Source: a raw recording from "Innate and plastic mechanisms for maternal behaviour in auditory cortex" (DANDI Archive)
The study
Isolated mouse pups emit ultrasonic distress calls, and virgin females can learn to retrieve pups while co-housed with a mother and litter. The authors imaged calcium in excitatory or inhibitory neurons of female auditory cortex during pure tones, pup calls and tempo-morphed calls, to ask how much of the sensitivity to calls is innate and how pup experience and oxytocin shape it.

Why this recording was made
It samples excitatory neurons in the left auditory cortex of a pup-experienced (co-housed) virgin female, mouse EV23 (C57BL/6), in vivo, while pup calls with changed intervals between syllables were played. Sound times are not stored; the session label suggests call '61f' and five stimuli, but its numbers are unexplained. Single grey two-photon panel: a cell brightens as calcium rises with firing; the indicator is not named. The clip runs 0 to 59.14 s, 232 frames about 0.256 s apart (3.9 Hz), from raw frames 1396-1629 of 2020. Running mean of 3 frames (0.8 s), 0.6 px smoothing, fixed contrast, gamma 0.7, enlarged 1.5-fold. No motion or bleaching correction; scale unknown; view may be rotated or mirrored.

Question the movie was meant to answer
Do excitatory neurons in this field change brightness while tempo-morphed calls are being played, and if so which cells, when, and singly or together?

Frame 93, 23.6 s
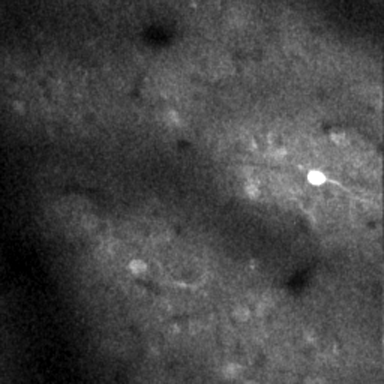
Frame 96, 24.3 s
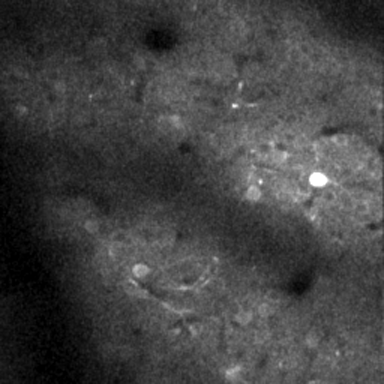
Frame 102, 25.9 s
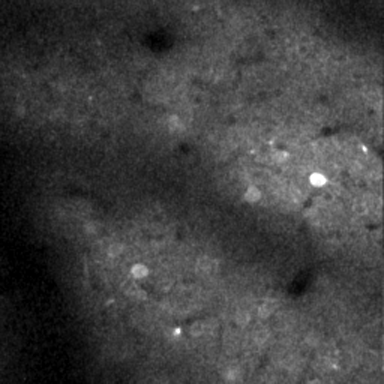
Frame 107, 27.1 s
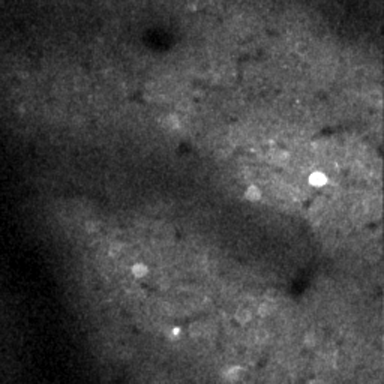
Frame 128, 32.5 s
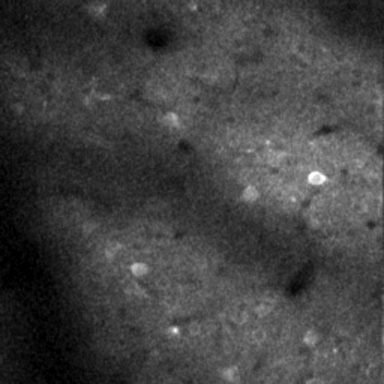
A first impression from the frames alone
Cortex appears to shift to a displaced position near 23 s and return near 52 s, with the strongest neuron bursting at both transitions. Seen: vessel spots and the lower evenly filled cell sit a small fraction of a soma to one side from about 23.6 s. They relax only partly over the next tens of seconds and are back near their starting position by about 52 s. The neuron in the brightest neuropil begins its two largest events at about 23.3 s and 52.2 s, at these transitions. Known: posture change, whisking or locomotion can move the brain and alter auditory cortical activity. Inference: this may be a lasting change of posture or arousal bracketed by two movements, and not two unrelated twitches, with the neuron following the transitions or the state. The notes treat the two movements as brief and separate. There are only two transitions, and moving tissue can also carry cells in or out of focus.

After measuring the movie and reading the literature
A brain jolt, slow recoil, and neuron bursts
In one recording of a mouse's auditory cortex the whole picture jolted sideways at about 23 seconds, crept partly back over half a minute and jolted briefly again at about 52 seconds; one neuron burst at both jolts but also five other times, and whether movement, sound or chance links them cannot be told from the film.

The first reader saw the cortex shift near 23 s, stay displaced and return near 52 s, with one neuron bursting at both moments, and suggested a lasting posture or arousal state. The test that would settle the cause, behaviour or sound times against all 2020 raw frames, cannot be run.

The shift is real. From 21 to 24 s the field moved by 5.4 px in x, with a brief 3 px excursion in y, against jitter of about 0.4 px. Four of four quadrants agree, as do dark features in the half without the active neuron (r 0.99). A three-frame average can blur onsets by a frame but cannot make an offset lasting 27 s.

The return is not as described. The offset decayed smoothly to about 2 px. At 52 s the field twitched, swinging to -0.6, +1.0 and -2.1 px, then was at 2.02 px against 2.05 before (left half 1.77 against 2.27). It later fell to 1.0 px, further than the decay fit predicts, so a partial return followed. Image content changed in both jolts and did not fully revert after the first, so a small focus change may have lasted. Two bouts, the first with slow recoil, fit better than a state with an entrance and an exit.

The neuron's rises at 23.3 and 52.2 s are confirmed, with soma and dendrites filling. They are two of seven rises, and five events saturate, so 'largest' is unmeasurable. It was at rest at 42-51 s (140.8, against 140.6 at 17-21 s) while the field stayed 1.8-3.2 px displaced, so it does not follow displacement.

Whether it follows movement is unresolved. Fast jolts were followed by a rise in 4 of 4 cases with whole-field motion (p 0.026) but 3 of 4 with left-half motion (p 0.086). Excluding the two large jolts, coupling is p 0.006 or 0.243 by the same two measures. Random shifts place a rise in both large jolts 17% of the time.

A lasting step over 4 px recurs in 1 of 5 other movies. Field brightening near jolts occurs in 4 of 4 here but 7 of 14 elsewhere, against base rates of 0.25-0.49. The neuron is not in the other fields.

Movement-linked activity in a subset of auditory cortical neurons is known (PMC13326863); the source paper could not be read. What remains is an ordinary movement event, and a warning that this clip needs registration before any sound response is read from it.

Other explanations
(a) Lasting posture or arousal state bracketed by two transitions (first reader). For: an offset persists; 4 of 7 rises fall between the two jolts, at 26.9-35.6 s; image content does not fully revert; dx falls to 1.0 px after the second jolt. Against: decay not plateau, little immediate reversal at 52 s, neuron at rest while displaced. About 10%.
(b) Sound or startle drives both movement and neuron. For: sounds were played; tones can evoke twitches (PMC13326863). Against: nothing direct; brightness folded at 20 frames shows a clear rhythm in the tone movie (6.7) but not here (1.55), which does not exclude sounds. About 30% as trigger, overlapping with the best explanation.
(c) Chance pairing of neuron and jolts. For: 17% of shifts hit both jolts, left-half tests not significant. Against: whole-field tests p 0.005-0.026. About 25%.
(d) Focus artefact makes the neuron look active. Against: filling of soma and dendrites with the soma in register. Under 3% for the bursts; likely for some dim rings and fibres.
(e) Registration biased by bright cells. Rejected for the offset, but it may inflate the whole-field coupling between speed and the neuron.

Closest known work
Nearest opened: PMC13326863 (passages). Whisking bouts with whole-body twitches; 399 of 6,359 (6.3%) layer 2/3 auditory cortex neurons modulated by spontaneous whisking; tones trigger near-identical twitches. Same: a subset of auditory cortical excitatory neurons active with small movements. Differs: they measured behaviour; here motion is read from the image, in one neuron. Left as new: at most one jolt followed by a slow tissue recoil, a mechanical detail not described in the passages read.
PMC10499203 (opened, search words not found; abstract): locomotion speed and sound jointly encoded in auditory cortex. Differs: running.
PMC8387235 (opened, passages): maternal behaviour and auditory cortex photometry; no movement analysis in those passages.
PMC10319800 (not opened; abstract): movement and posture activity in rat cortex including auditory. Differs: freely moving rats.
PMC7318612 (not opened; abstract): z-motion artefacts in behaving animals.

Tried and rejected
A first neuron trace used a wrong position; a check located the cell. A claim in my first draft that the 31 s step in rec_15980512 lacked field brightening was by eye and wrong: brightness there reaches its 93rd percentile. Folding for sound rhythm found the tone movie's 20 frames but no clear period here. An ROI screen of motion coupling gave 25 of 80 at p<0.05 here against 15, 13, 12, 9 and 3 of 80 elsewhere; ROIs are correlated and blur contributes, so it is not evidence of an ensemble. Neuron-motion coupling is not robust to the motion estimate.
Processing: the 3-frame mean can spread onsets by about one frame (0.26 s) and soften jolts, and smears a moving soma; it cannot make a 27 s offset. Fixed contrast clips peaks. The one-minute excerpt limits the count to two large jolts and hides any earlier or later ones. The view is a single plane, not a projection, so out-of-plane motion is not measured.

